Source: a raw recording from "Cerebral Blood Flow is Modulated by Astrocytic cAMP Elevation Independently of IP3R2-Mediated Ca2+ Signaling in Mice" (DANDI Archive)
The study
The authors ask whether a rise in cAMP in astrocytes, which wrap the brain's blood vessels, changes vessel diameter, and whether that needs calcium release through IP3R2. In the bPAC mice, astrocytes carry a bacterial enzyme that makes cAMP under blue light.

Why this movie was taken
It is one of many recordings, from the control group compared with bPAC mice, and may be uneventful. An awake female C57BL/6j mouse, 11 weeks old, got a 1 s blue-light pulse. Somatosensory cortex is seen from above by one-photon macroscope. Left: fluorescence of Pink Flamindo in astrocytes, brighter as cAMP rises; vessels are dark and single cells are not resolved. Right: smoothed change from the first 18 s, mid-grey none, white brighter, black dimmer (-12% to +12%). Blood volume, movement and bleaching also alter brightness; motion and bleaching are uncorrected. The clip runs 0 to 119.2 s in 150 frames, each averaging 4 raw frames (0.8 s). Blue light is on from 18.9 to 19.9 s; the even flash then is light leaking into the camera. It is an excerpt, reduced in size, possibly rotated or mirrored. Scale not recorded.

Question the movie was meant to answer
In a control mouse, does the astrocyte cAMP signal or the appearance of the vessels change after the blue-light pulse, and if so where and when?

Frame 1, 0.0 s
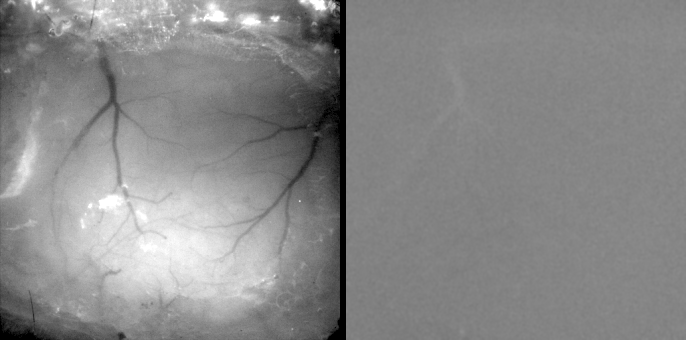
Astrocytes in the somatosensory cortex of this awake mouse sit at their resting cAMP level, reported by Pink Flamindo as a diffuse glow pooled from many unresolved cells. Over them lie two large trees of pial vessels, dark because haemoglobin absorbs light; which are arteries and which veins cannot be told from this frame. Astrocyte endfeet wrap the vessels inside the tissue, while smooth muscle sets the diameter of arteries and arterioles. In other work, noradrenaline acting on β-adrenergic receptors raises astrocyte cAMP through adenylyl cyclase, and phosphodiesterases remove it.

The experiment asks whether raising astrocyte cAMP is enough to change vessel diameter. This control mouse should lack the light-driven cyclase bPAC, so its blue pulse tests for effects of light alone, such as warming, sensor photochemistry or arousal if the animal sees the flash.

Before the pulse, the cortex is close to its own 18 s average, with the change map almost uniformly mid-grey. Only the trunk and first branches of one vessel tree stand out, slightly brighter than average. Those vessels probably hold a little less blood or are slightly narrower now than over the rest of the baseline, as spontaneous vasomotion or arousal could produce, though a small tissue shift could also do it. A cAMP rise confined to that outline is less likely.

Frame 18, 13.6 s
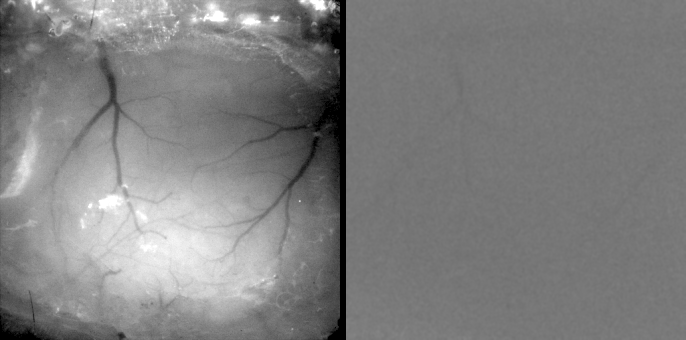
The cortex goes through a broad brightening and rebound before any blue light, so it has spontaneous swings that a light response would have to exceed. At 4.8 s the brain shifts sideways very slightly and the window's edge near the vessel trunk brightens, as a small body movement would cause. By 5.6 s that shift is gone, yet the tissue peaks about 1.5% above baseline and both pial vessel trees stand out as brighter still. By 8.8 s the tissue is about 0.8% below baseline and both trees are dark.

A brief fall and then rise in blood fits, because haemoglobin absorbs light in the vessels and in the tissue between them. In other work on awake mice, fidgeting drives much of the spontaneous haemodynamic signal (PMC8802326). Defocus during the movement could add to it. Vessel widths stay within about 2% of baseline.

Astrocytes would be unlikely to raise and clear cAMP over about 3 s across the whole field, so Pink Flamindo gives no clear sign of a cAMP change. The tissue then stays within about 1% of baseline to 13.6 s.

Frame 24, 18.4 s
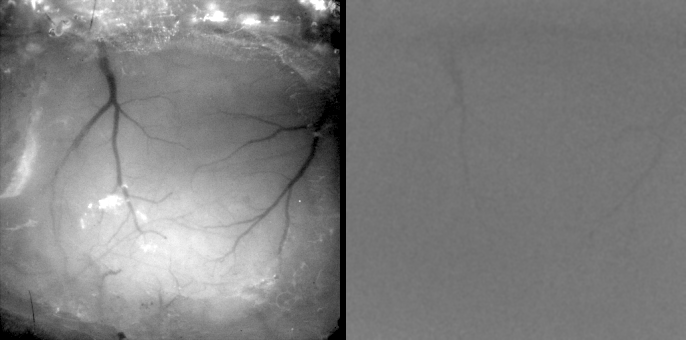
The cortex shows no sustained change before the pulse, but it keeps flickering by about 1%. Tissue and vessels dim together at 13.6, 16.0 and 18.4 s and recover in between. Three dips are too few to establish a 2.4 s rhythm, and the rest of the baseline does not repeat it. Breathing or heartbeat alone is an unlikely source, because in another recording of this mouse under ketamine-xylazine the tissue hardly swings (standard deviation about 0.1%).

The brain stays in place to within a small fraction of a pixel during these dips, so sideways movement has little support, although a slight focus change would be harder to detect. Blood volume changing with the awake state, perhaps with whisking or fidgeting, is the more likely cause. No vessel visibly widens.

Pink Flamindo signal in the tissue between vessels follows the same flicker almost evenly. Astrocyte cAMP is unlikely to rise and fall this fast and this uniformly. No light flash is visible yet, so the dark vessels at 18.4 s should not be counted as a light response.

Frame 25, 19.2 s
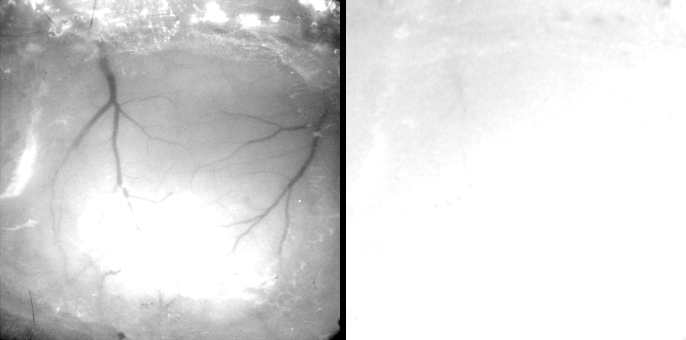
The blue pulse is now reaching the cortex, but astrocyte cAMP cannot be read while it lasts. Most of the field jumps past the change map's upper limit within one frame, and the non-neural window margin brightens too, so this is mainly leaked light rather than Pink Flamindo reporting cAMP. The brightest tissue is saturated, and the fine distal vessel branches there are swamped, not constricted. The larger trunks and branches outside that patch keep the same course, with no clear change in width.

In bPAC mice, cyclase activity would start during this pulse, with cAMP accumulating quickly. These control astrocytes should lack that enzyme, so any later change would need another cause, such as arousal from seeing the flash or slight warming. Sensor photochemistry is also possible: Pink Flamindo is built on mApple, and another mApple-based sensor, R-GECO1, brightens under blue light and relaxes with a half-life below one second (PMC3586699). However, blue light alone caused little increase in cultured cells carrying only Pink Flamindo (PMC5544736). Only frames lying wholly after the pulse can test these.

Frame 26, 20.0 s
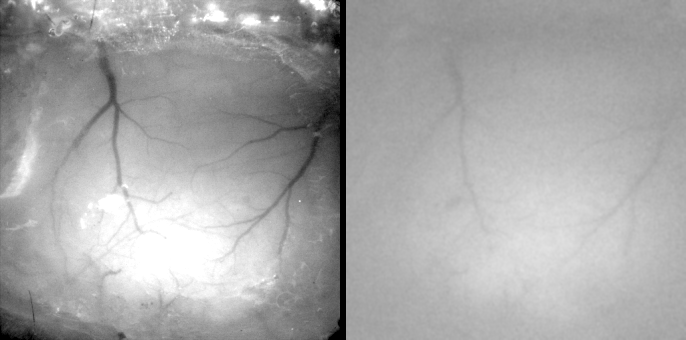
The cortex is still showing the tail of the blue pulse, so this moment says nothing about astrocyte cAMP. The change map falls from beyond its upper limit to a modest rise of about 5% within one frame, strongest in the brightly lit lower half and weaker over the vessel trees. No leak showed in the frame labelled 18.4 s, so each frame probably averages light from either side of its label. This one would then include the last part of a pulse that ended at 19.9 s. The remaining brightness is about 40% of the flash frame's where that frame was not saturated, which is what such a tail would leave. A little light-induced brightening of Pink Flamindo itself cannot be separated from it.

The pial vessels keep their course and show no clear change in width. The fine distal branches reappear because glare no longer hides them, not because they dilated. Their darker outlines on the map probably reflect sparse sensor signal and haemoglobin absorption, although a little added blood cannot be excluded.

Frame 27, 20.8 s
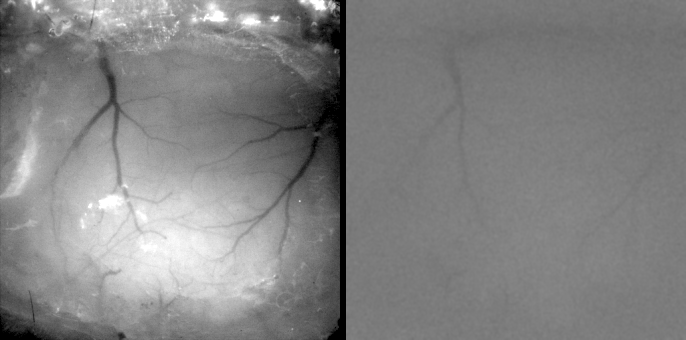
The cortex is back close to its pre-pulse state about a second after the light ended, with no sign that the astrocytes are gaining cAMP. The tissue between vessels falls from about 5% above baseline to just below it within one frame, as the end of leaked light would. In a bPAC mouse recorded in the same way, tissue at this time is already about 15% above baseline and takes over a minute to recover, so a response of that kind would be obvious here. A very brief photochemical effect on the sensor remains possible.

The trunk and branches of both vessel trees are slightly darker than the tissue, by almost 1% in the trunk, and so is the window's edge beside it. Both features appeared at 18.4 s, before the light, and the trunk was as dark at 8.8 s. The brain has not shifted sideways, so a brief gain in blood or a slight focus change fits better than movement across the field. Vessel widths stay within about 1% of baseline. A slower cAMP or vascular response could still emerge over the coming seconds.

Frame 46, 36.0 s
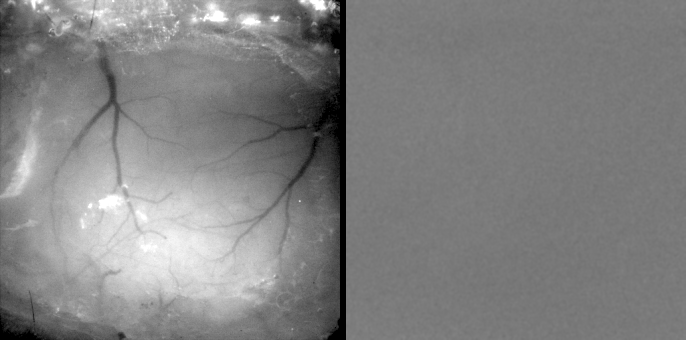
Astrocyte cAMP shows no detectable rise in the 16 s after the pulse, when a light-driven increase would have had time to build. Pink Flamindo in the tissue between vessels averages about 0.6% below baseline and flickers by about 1%, with no patch that grows or persists. It is dim at 25.6 s, near baseline at 28.0 s, dim again by about 1.2% at 29.6 s and back at 31.2 and 33.6 s. This fits astrocytes lacking bPAC, though a small rise could be hidden by bleaching or blood volume.

The pial vessels do not respond in any sustained way either. Both trees turn slightly bright at 28.0 s, dark at 29.6 s and bright again at 31.2 s, and the contrast is almost gone by 36.0 s. Their average width over this period stays within 1% of its pre-pulse value, which argues against a light-driven dilation or constriction of more than a few percent. Similar flicker occurred before the light. The brain barely shifts during it, so small changes in blood content are more likely than sideways movement, though slight defocus remains possible.

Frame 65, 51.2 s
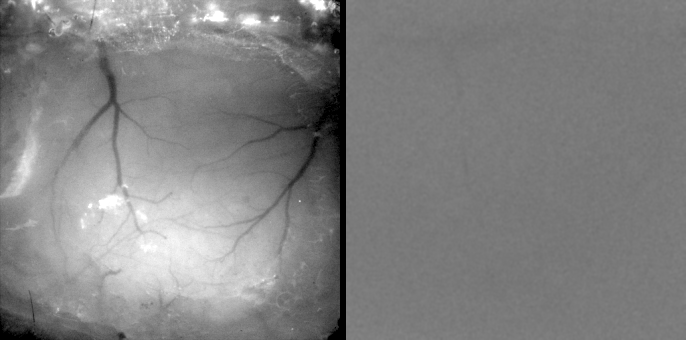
The cortex keeps fluctuating around its pre-pulse state, and the astrocytes show no delayed cAMP rise by 51.2 s, about 31 s after the light ended. Pink Flamindo brightens slightly and almost evenly to about 0.6% above baseline at 42.4 s, drops to 1.4% below it by 44.8 s, recovers by 47.2 s and dips again at 48.8 s. In other work, astrocyte cAMP took tens of seconds to peak even during prolonged noradrenaline release (PMC6981284), so swings this quick are better explained by blood volume, focus or illumination. There is only slight progressive dimming, so bleaching is unlikely to be hiding a large cAMP increase.

Both vessel trees follow the tissue: they are bright at 42.4 s, dark at 44.0 to 44.8 s and at 48.8 s, and fading at 51.2 s. The brain hardly shifts during these reversals, so a brief gain and loss of blood is more likely than sideways movement. No vessel visibly changes width, which argues against a large, sustained vascular response, though small diameter changes would escape this view.

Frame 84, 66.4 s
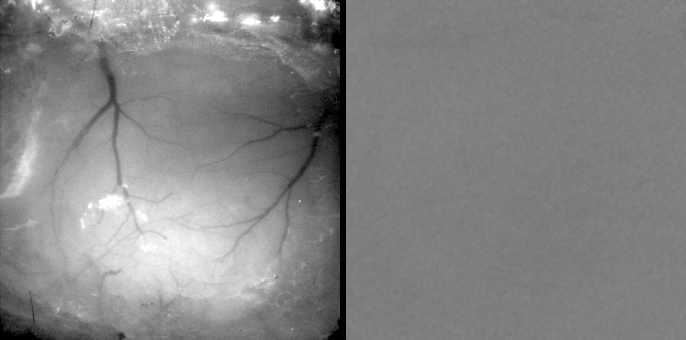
The cortex keeps flickering to 66.4 s, about 46 s after the light ended, and the astrocytes show no late cAMP rise. Pink Flamindo swings between about 0.3% and 1.4% below baseline from 51.2 to 59.2 s, climbs to baseline at 61.6 s, dims by about 1.2% at 64.0 s, rises just above baseline at 65.6 s and is back near mid-grey at 66.4 s. Astrocytes would be unlikely to raise and clear cAMP so evenly within a few seconds, so blood volume, focus or illumination is the better explanation.

Both pial vessel trees swing with the tissue: they are dark at 56.8 s, bright at 58.4 and 61.6 s, dark again at 64.0 s, bright at 65.6 s and gone from the map at 66.4 s. A repeated loss and regain of blood would fit, and the brain stays in place to within about a tenth of a pixel. Similar swings preceded the pulse. No vessel visibly changes width, so there is still no sign of a delayed light response.

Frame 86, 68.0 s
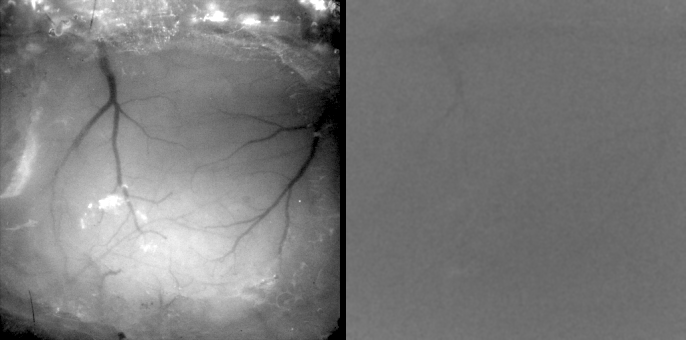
The cortex dims evenly over 1.6 s, more likely from added blood, focus or illumination than from falling astrocyte cAMP. From near baseline at 66.4 s, the tissue darkens in two steps to roughly 2% below it at 68.0 s, with no patch leading. Phosphodiesterases would be unlikely to lower cAMP so uniformly and so fast, and bleaching does not proceed in such steps.

Both vessel trees are faintly darker than the tissue at 67.2 s, but by 68.0 s mainly the trunk and first branches of one tree still stand out. More haemoglobin across the cortex, perhaps with arousal, would fit. The window's edge darkens by about as much as the tissue, so a change in focus or illumination may contribute, but the brain does not measurably shift sideways. No vessel visibly widens.

The dip begins about 47 s after the light ended and resembles earlier swings, so nothing ties it to the pulse. Whether it persists will help separate a lasting blood-volume change from brief flicker.

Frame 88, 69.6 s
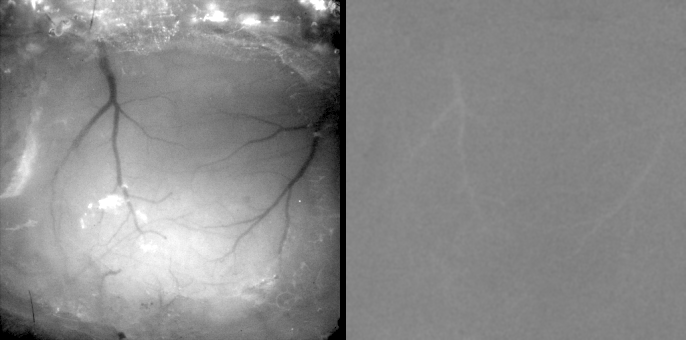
The cortex reverses its dip within 1.6 s, so the dimming was a brief fluctuation rather than a lasting fall in astrocyte cAMP or a sustained gain in blood. Pink Flamindo in the tissue between vessels climbs evenly from about 2% below baseline at 68.0 s to about 0.7% below at 68.8 s and just above it at 69.6 s. No patch leads, and astrocytes would be unlikely to make cAMP so fast and so uniformly.

The pial vessels switch from faintly dark to faintly bright. The middle branch of one tree already stands out at 68.8 s, while the tissue is still dim, and both trees do by 69.6 s. A short fall in the haemoglobin they carry would fit, perhaps the rebound of an arousal-driven swing. The window's edge brightens about as much as the tissue and does not lead it, and the brain does not measurably shift, so movement has little support here, though a focus or illumination change remains possible. No vessel visibly narrows, and nothing ties this swing to the pulse about 50 s earlier.

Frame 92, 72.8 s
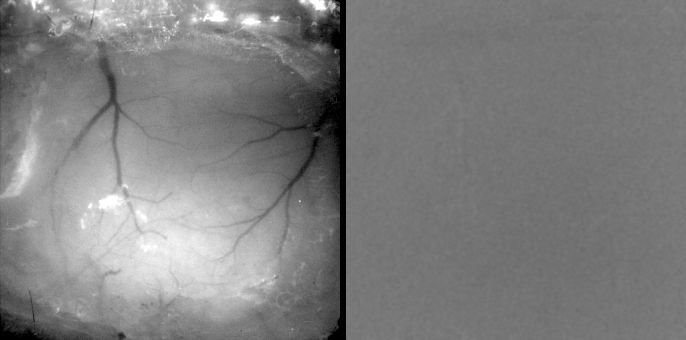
The cortex dims again, this time over about 3 s. A small gain in tissue blood volume is a more likely cause than a local fall in astrocyte cAMP. Pink Flamindo in the tissue drops from just above baseline at 69.6 s to slightly below it at 70.4 s, then drifts to roughly 1% below by 72.8 s, with no patch leading. In other work on awake mice, blood volume rises over a few seconds after movement or arousal, but neither is recorded here. A broad cAMP decline or an illumination drift cannot be excluded.

The pial vessels lose their brightness by 70.4 s, when a thin dark line follows the middle branch of one tree. At 72.0 and 72.8 s, faint bright and dark traces lie along that branch, as a slight sideways brain shift would produce. The shift is under a tenth of a pixel, enough to explain the paired traces but not the even dimming of the tissue. No vessel visibly changes width, and nothing ties this dip to the pulse.

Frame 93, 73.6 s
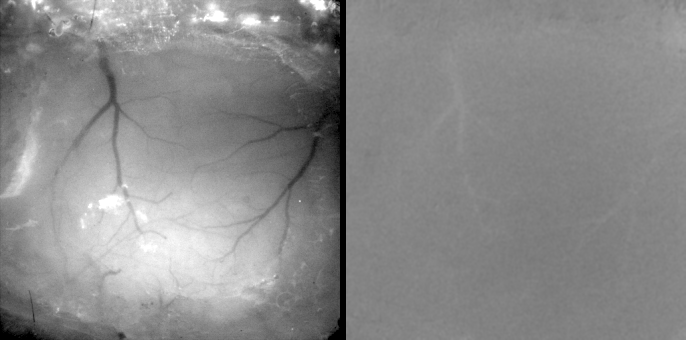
The cortex rebounds within a single 0.8 s frame, so the slow dimming up to 72.8 s was not a lasting fall in astrocyte cAMP. Pink Flamindo in the tissue goes from roughly 1% below baseline to slightly above it. The gain is broad but a little stronger toward the window margin near the vessel trunks than in the brightly lit lower half. Astrocytes would be unlikely to make cAMP this fast across the whole field.

Both pial vessel trees brighten with the tissue, most clearly the trunk and first branches of one and the main branch of the other. A brief loss of haemoglobin would fit, but the uneven change at the margin suggests that brain movement or a focus shift contributes. My last note therefore leaned too far toward a slow gain in blood volume. No vessel visibly narrows, and this swing resembles the one at 69.6 s, so nothing ties it to the pulse about 54 s earlier.

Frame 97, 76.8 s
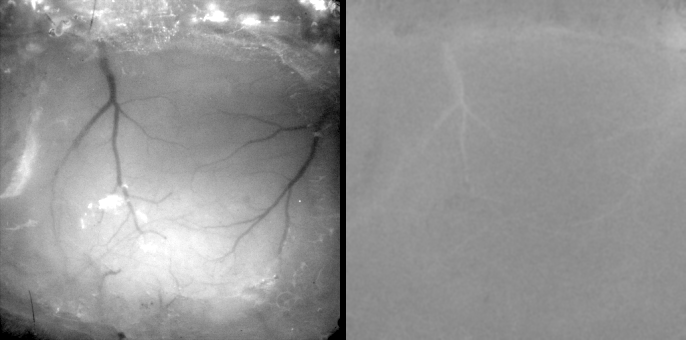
The cortex brightens further, more likely because it holds less blood while the brain moves slightly than because astrocytes make cAMP. Both pial vessel trees stand out at 75.2 s, when the tissue has slipped back to baseline. At 76.0 s the traces reach finer branches while Pink Flamindo in the tissue rises too, to almost 2% above baseline by 76.8 s. The vessels' absorption is about 10% below its baseline at 75 to 76 s. Less haemoglobin, first over the vessels and then in the tissue, would fit, perhaps as the animal moves or is aroused.

By 76.8 s the distal traces fade, leaving mainly the trunk and first branches of one tree. Movement is real here: the brain shifts sideways by about a seventh of a pixel at 75.2 s, when the window's far margin shows a bright line, and the edge near the trunks brightens at 74.4 and 76.8 s. The same tree reads about 3% narrower at 76.8 s and the other about 2%, so a slight constriction is possible but close to the measurement noise.

The tissue rises by 2% within 1.6 s, as fast as the swing at 69.6 s, which is too quick and uneven in time for a broad astrocyte cAMP increase. It starts over 50 s after the pulse.

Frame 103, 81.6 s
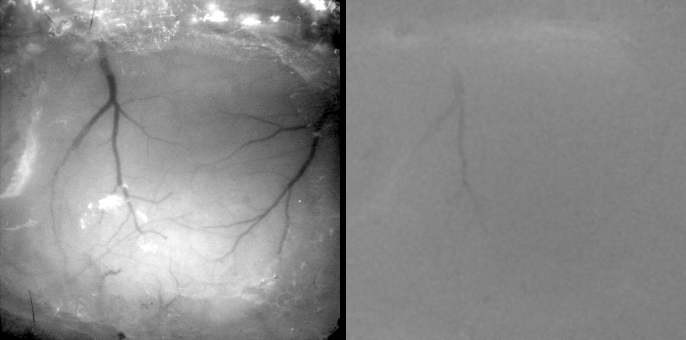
The cortex ends its brightening in abrupt steps, which argues against a broad astrocyte cAMP rise. Pink Flamindo in the tissue drops within one frame at 77.6 s, climbs again to its highest post-pulse level, about 2% above baseline, at 80.0 s and falls back close to baseline at 80.8 and 81.6 s, almost everywhere together. Astrocytes would be unlikely to make and clear cAMP so quickly across the field.

The two vessel trees now begin to part. Both are faintly bright at 80.0 s, but by 80.8 s the trunk and middle branch of one tree turn dark, and a side branch joins by 81.6 s, while the other tree hardly changes. The darkening tree also widens, from about 3% narrower than baseline at 76.8 s to about 2% wider at 81.6 s. Blood returning to a dilating vessel would do this. In other work, even brief movements dilate pial arteries (PMC8802326), so this tree may be arterial. The window margin above its trunk stays bright, so some tilt or defocus persists, but the change is about a minute after the pulse and nothing ties it to the light.

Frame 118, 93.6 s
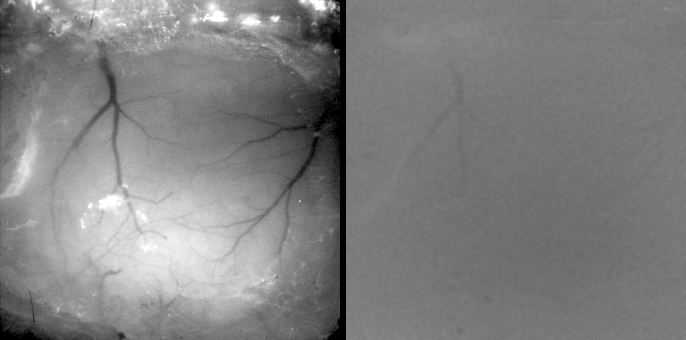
One pial vessel tree dilates by about 4 to 5% and stays darker than its baseline through these 12 s. Its trunk and first branches are darkest at 82.4 s, reach their greatest width at about 86 to 87 s and are still slightly wide at 93.6 s. The vessels become both wider and more absorbing, which defocus would not do, since blur widens a vessel but makes it shallower. The other tree keeps its width to within about 2%. A pial artery relaxing while a vein does not would fit: in other work, body movements and whisking dilate pial arteries within seconds, whereas veins widen slowly over tens of seconds (PMC8802326). The brain moved at about 74 to 80 s, so movement or arousal is the likely trigger. Smooth muscle relaxation is inferred, not seen.

Pink Flamindo in the tissue drifts from near baseline to roughly 1 to 1.5% below, most in the brightly lit lower half. Added tissue blood, bleaching or illumination drift could do this, as could a small cAMP decline. Astrocytes show no cAMP rise alongside the dilation, and an onset about a minute after the pulse makes a link to the light unlikely.

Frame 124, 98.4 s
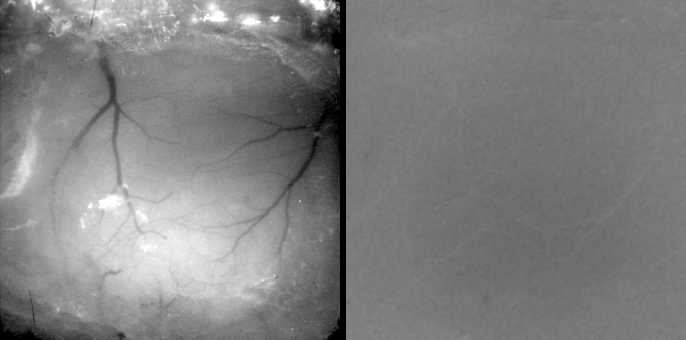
The dilated pial tree returns to its resting width over these 5 s, ending a dilation that lasted about 15 s. Its width falls from about 1% above baseline at 93.6 to 96.0 s to slightly below it by 97.6 and 98.4 s. Its trunk and first branches stay faintly dark to 97.6 s, then vanish from the map at 98.4 s. Smooth muscle regaining tone would fit, if this tree is arterial.

At 98.4 s the main branch of the other tree and some fine distal branches turn faintly bright. A brief drop in their haemoglobin would fit, but these traces are partly one-sided and the brain has shifted by almost a tenth of a pixel, so a small movement or tilt probably contributes to the one-frame switch.

Pink Flamindo in the tissue barely follows this flip, staying roughly 1 to 2% below baseline, most in the brightly lit lower half. Bleaching or illumination drift could hold it there, and a small cAMP decline cannot be excluded. Astrocytes show no cAMP rise almost 80 s after the pulse.

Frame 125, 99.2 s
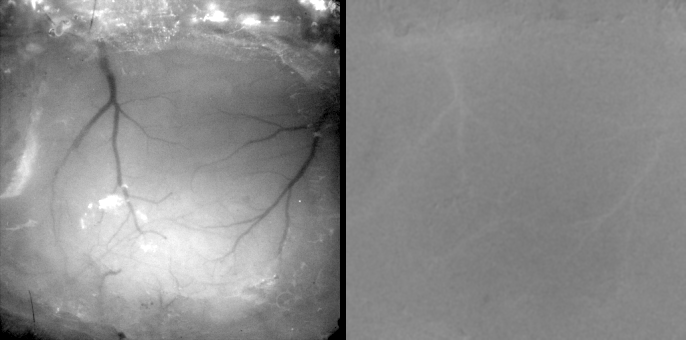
The cortex rebounds across the whole field within one 0.8 s frame, too fast and too even for astrocytes to be making cAMP. Pink Flamindo in the tissue rises from roughly 1% below baseline to slightly above it, with no patch leading. Bleached sensor would not recover like this, so the step itself needs another cause. The brightly lit lower half only regains its baseline while the window margin exceeds it by about 1%, so a slight loss from bleaching may remain under the swing.

The trunk and first branches of the tree that had been dark until 97.6 s now turn faintly bright, joining the other tree's main branch. A brief fall in haemoglobin across both trees and the tissue would fit, but the window margin near the trunk brightens too, so movement or defocus probably contributes. The widths of both trees read about 2% below baseline, which is close to the measurement noise, so a constriction cannot be claimed from this frame. The swing resembles those at 69.6 and 73.6 s, and nothing ties it to the pulse about 79 s earlier.

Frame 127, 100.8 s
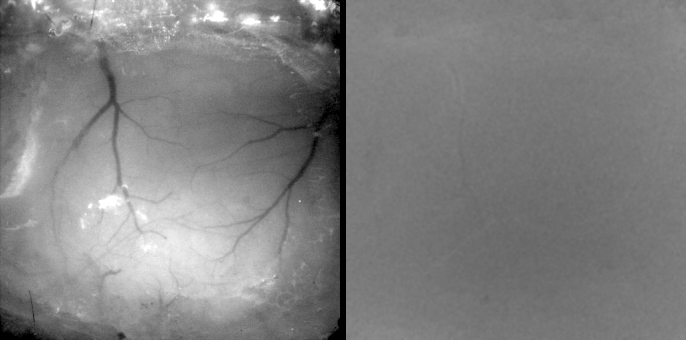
The cortex gives back its one-frame rebound within 1.6 s, so the brightening at 99.2 s was another short swing and not astrocytes making cAMP. Pink Flamindo in the tissue falls from slightly above baseline to roughly 1 to 2% below it by 100.8 s. The drop is broad and deepest in the brightly lit lower half, where slight bleaching probably adds to it. A little more tissue blood, movement or an illumination change would fit; phosphodiesterases would be unlikely to lower cAMP this fast across the field.

Both pial vessel trees lose their bright traces by 100.0 s, when a thin dark line follows the middle branch of one tree. Paired bright and dark lines along its trunk at 100.0 and 100.8 s suggest a bright rim around a slightly narrower vessel or a slight brain shift, more than added haemoglobin. Both trees read about 3 to 4% narrower than baseline at 100.0 s. That could be a brief constriction, but both trees share it, so a focus change is at least as likely.

About 81 s after the pulse, there is still no light response.

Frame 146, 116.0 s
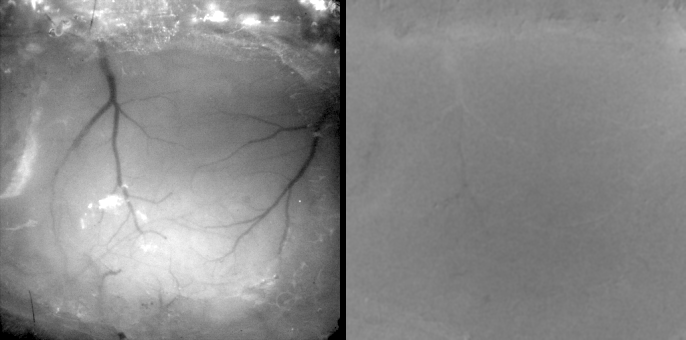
The cortex dims to its lowest level and then brightens, and a passing gain and loss of blood combined with brain movement explains this better than astrocytes making cAMP. After a one-frame rebound of both trees at 101.6 s, Pink Flamindo in the tissue falls to roughly 2 to 3% below baseline at 104.8 s, while the trunk and middle branch of one pial tree are dark. It recovers slowly to 108.8 s and then jumps at 109.6 s.

The brain moves at that jump, by up to a third of a pixel at 110.4 s and again at 113.6 s, with smaller shifts between. Both trees are bright from 109.6 to 112.0 s, with about 5 to 10% less absorption than at baseline, and read 2 to 3% narrower, the trunk most. Less haemoglobin would fit, perhaps with a slight constriction during arousal, but the movement leaves room for defocus.

By 116.0 s the trunk and first fork stay faintly bright while the middle branch below turns dark, so no uniform change in blood explains the map. The non-neural edge brightens and becomes mottled too, as expected from movement. The brightly lit lower half remains slightly dim, so mild bleaching there is plausible. A small arousal-driven cAMP rise cannot be excluded, but an onset over 85 s after the pulse makes a light response unlikely.

